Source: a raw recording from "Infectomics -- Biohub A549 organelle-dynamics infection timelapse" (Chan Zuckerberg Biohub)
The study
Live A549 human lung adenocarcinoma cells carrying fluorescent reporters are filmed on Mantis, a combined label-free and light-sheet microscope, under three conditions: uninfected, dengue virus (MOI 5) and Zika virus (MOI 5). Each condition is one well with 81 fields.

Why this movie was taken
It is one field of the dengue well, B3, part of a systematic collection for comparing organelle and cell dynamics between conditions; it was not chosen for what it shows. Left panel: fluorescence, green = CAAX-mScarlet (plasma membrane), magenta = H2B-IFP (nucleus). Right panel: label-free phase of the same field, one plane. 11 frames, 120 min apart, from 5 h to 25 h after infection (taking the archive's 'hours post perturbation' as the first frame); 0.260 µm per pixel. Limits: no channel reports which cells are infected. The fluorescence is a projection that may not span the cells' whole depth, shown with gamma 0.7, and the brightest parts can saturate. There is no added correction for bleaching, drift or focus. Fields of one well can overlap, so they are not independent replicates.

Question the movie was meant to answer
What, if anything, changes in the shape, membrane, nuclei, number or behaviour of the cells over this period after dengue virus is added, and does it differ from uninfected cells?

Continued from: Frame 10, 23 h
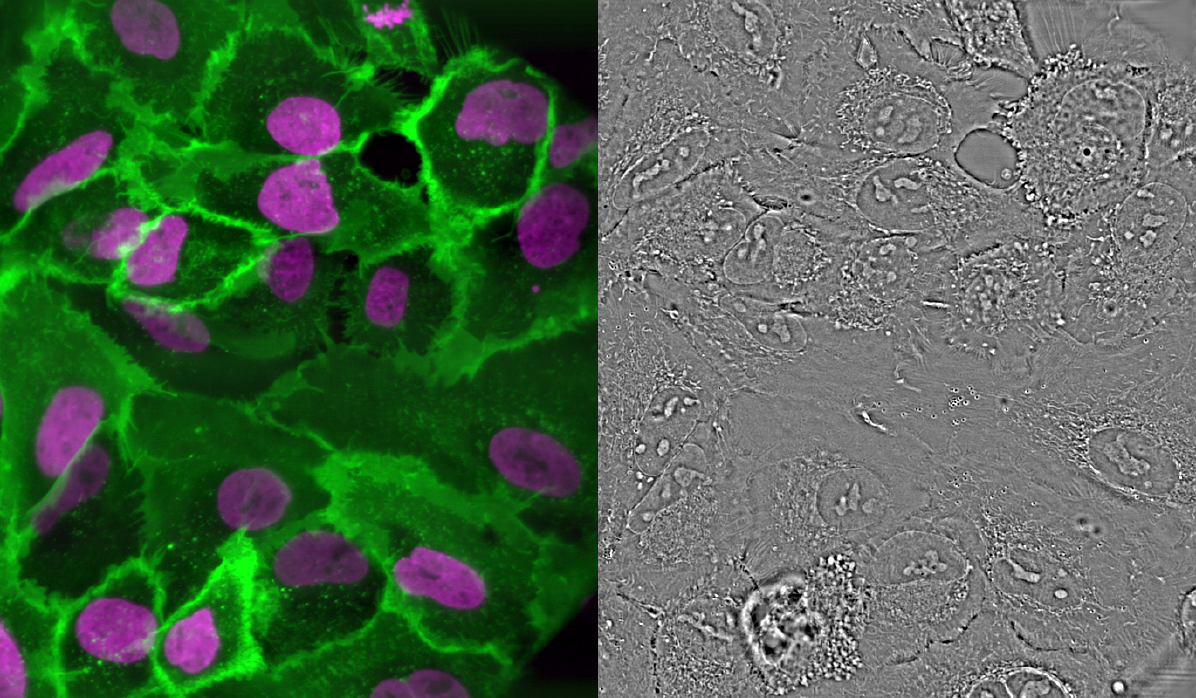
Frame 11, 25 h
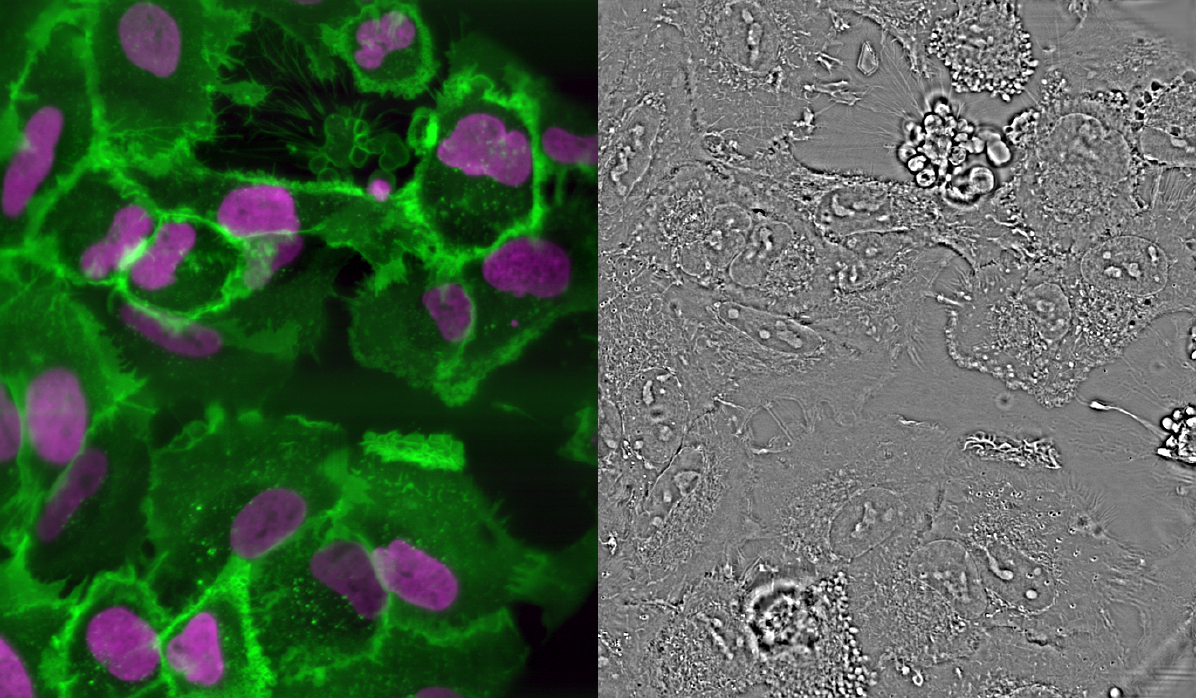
Death and retraction have become the main events of this last interval. One cell near the upper hole has collapsed into membrane-bound, CAAX-ringed blebs beside a dense H2B ball about 6 µm across, and fine retraction fibres fan over the ground it held. This is probably apoptosis: caspases typically drive contraction and blebbing as chromatin condenses. The likely victim is the bright-nucleus cell that lay above the lobed one; its nucleus is gone, and granules were already crowded round it at 23 h.

The large, flat cell across the middle has also withdrawn. Its nucleus is missing, and a refractile cluster trailing a thread lies at the right edge, suggesting a third death, though mitotic rounding is possible. A wide gap remains beside a folded, CAAX-rich margin; bare ground, almost absent at 21 h, is back to about 3% of the field.

The dim-H2B daughters are now about 48 µm apart, supporting completed division. The top-edge cell is compact and blebby, with smoother, lobed H2B in one body, possibly after abnormal mitotic exit.

Three uninfected fields stayed closed at this age, so late dengue damage is plausible, but an uninfected cell also collapsed this way early on. In other work, dengue-2-infected A549 cells still looked like mock-infected ones at 28 h (PMC3966871), so imaging stress, crowding or well differences could contribute.

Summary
A549 cells keep a loose sheet by crawling, spreading and remaking contacts, while division adds cells and death removes them. At 5 h, CAAX-rich ruffled margins bordered open gaps. The cells spread into this space, closed the central hole by 13 h and flattened much of their folded membrane into lamellae, while neighbours kept swapping places by 15–25 µm in two hours. One cell with condensed H2B at 7 h had two nuclei and a CAAX-rich boundary at 9 h; the boundary was gone at 11 h, so cytokinesis very probably regressed, leaving a binucleate cell. Two dim-H2B cells then divided, one by 17 h and the other, with condensing chromatin at 21 h, by 23 h; a top-edge cell was in mitosis at 23 h.

Around 19 h the binucleate cell probably died, and neighbours covered its ground while refractile remains stayed among them. By 25 h the balance had shifted toward loss: one cell near the upper gap had collapsed into CAAX-ringed blebs beside a dense H2B ball, probably by apoptosis, another may have died, and wide gaps reopened.

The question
From 5 to 21 h the cells spread until bare ground fell from about 15% of the field to almost none; by 25 h it was back to about 3%. Membrane became mostly flatter, then folded and retracted again at some margins by 23–25 h. Nuclei stayed mostly intact, though some were lobed or paired, and one cell carried a probable micronucleus throughout. Divisions appeared at 7–9, 17 and 23 h; probable deaths at 19 and 25 h. Cells moved and left the field, so net number is unreliable.

Three uninfected fields also spread, divided and closed their gaps, but stayed closed to 25 h. Two other dengue fields regained bare ground late, with collapsing cells, as here. So early behaviour does not differ visibly, and late retraction and death look more common with dengue. This is suggestive only: each condition is one well, fields may overlap, infection is unmarked, and an uninfected cell also collapsed into blebs with dense H2B at 7 h. In other work, A549 cells at the same dose of dengue-2, all infected, looked like mock-infected cells at 28 h (PMC3966871), although stress signalling was detected by 24 h (PMC2045667).

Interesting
1. Failed division may have preceded death: the cell left binucleate by 11 h was gone by 19 h, with refractile remains nearby. Binucleation could have triggered stress or p53 signalling, but large multinucleate cells in two uninfected fields survived all 20 h, so the link is weak. Faster imaging and lineage tracking across wells, with a caspase reporter, would test it.

2. The remains persisted among living cells from 19 to 25 h without matching H2B. They first moved with one neighbour, then lay over a second, CAAX-rich one. Persistence is fairly certain, engulfment speculative. Three-dimensional CAAX imaging with a phagosome-acidification reporter could distinguish engulfment from surface attachment.

3. Bare ground reopened in all three dengue fields examined and in none of three uninfected ones. Infected cells might weaken their adhesion or die late, dying cells might loosen neighbours, or the wells might simply differ. The contrast is fairly clear in these fields, its cause unknown. Viral antigen, interferon and caspase markers over independent wells would test these ideas.

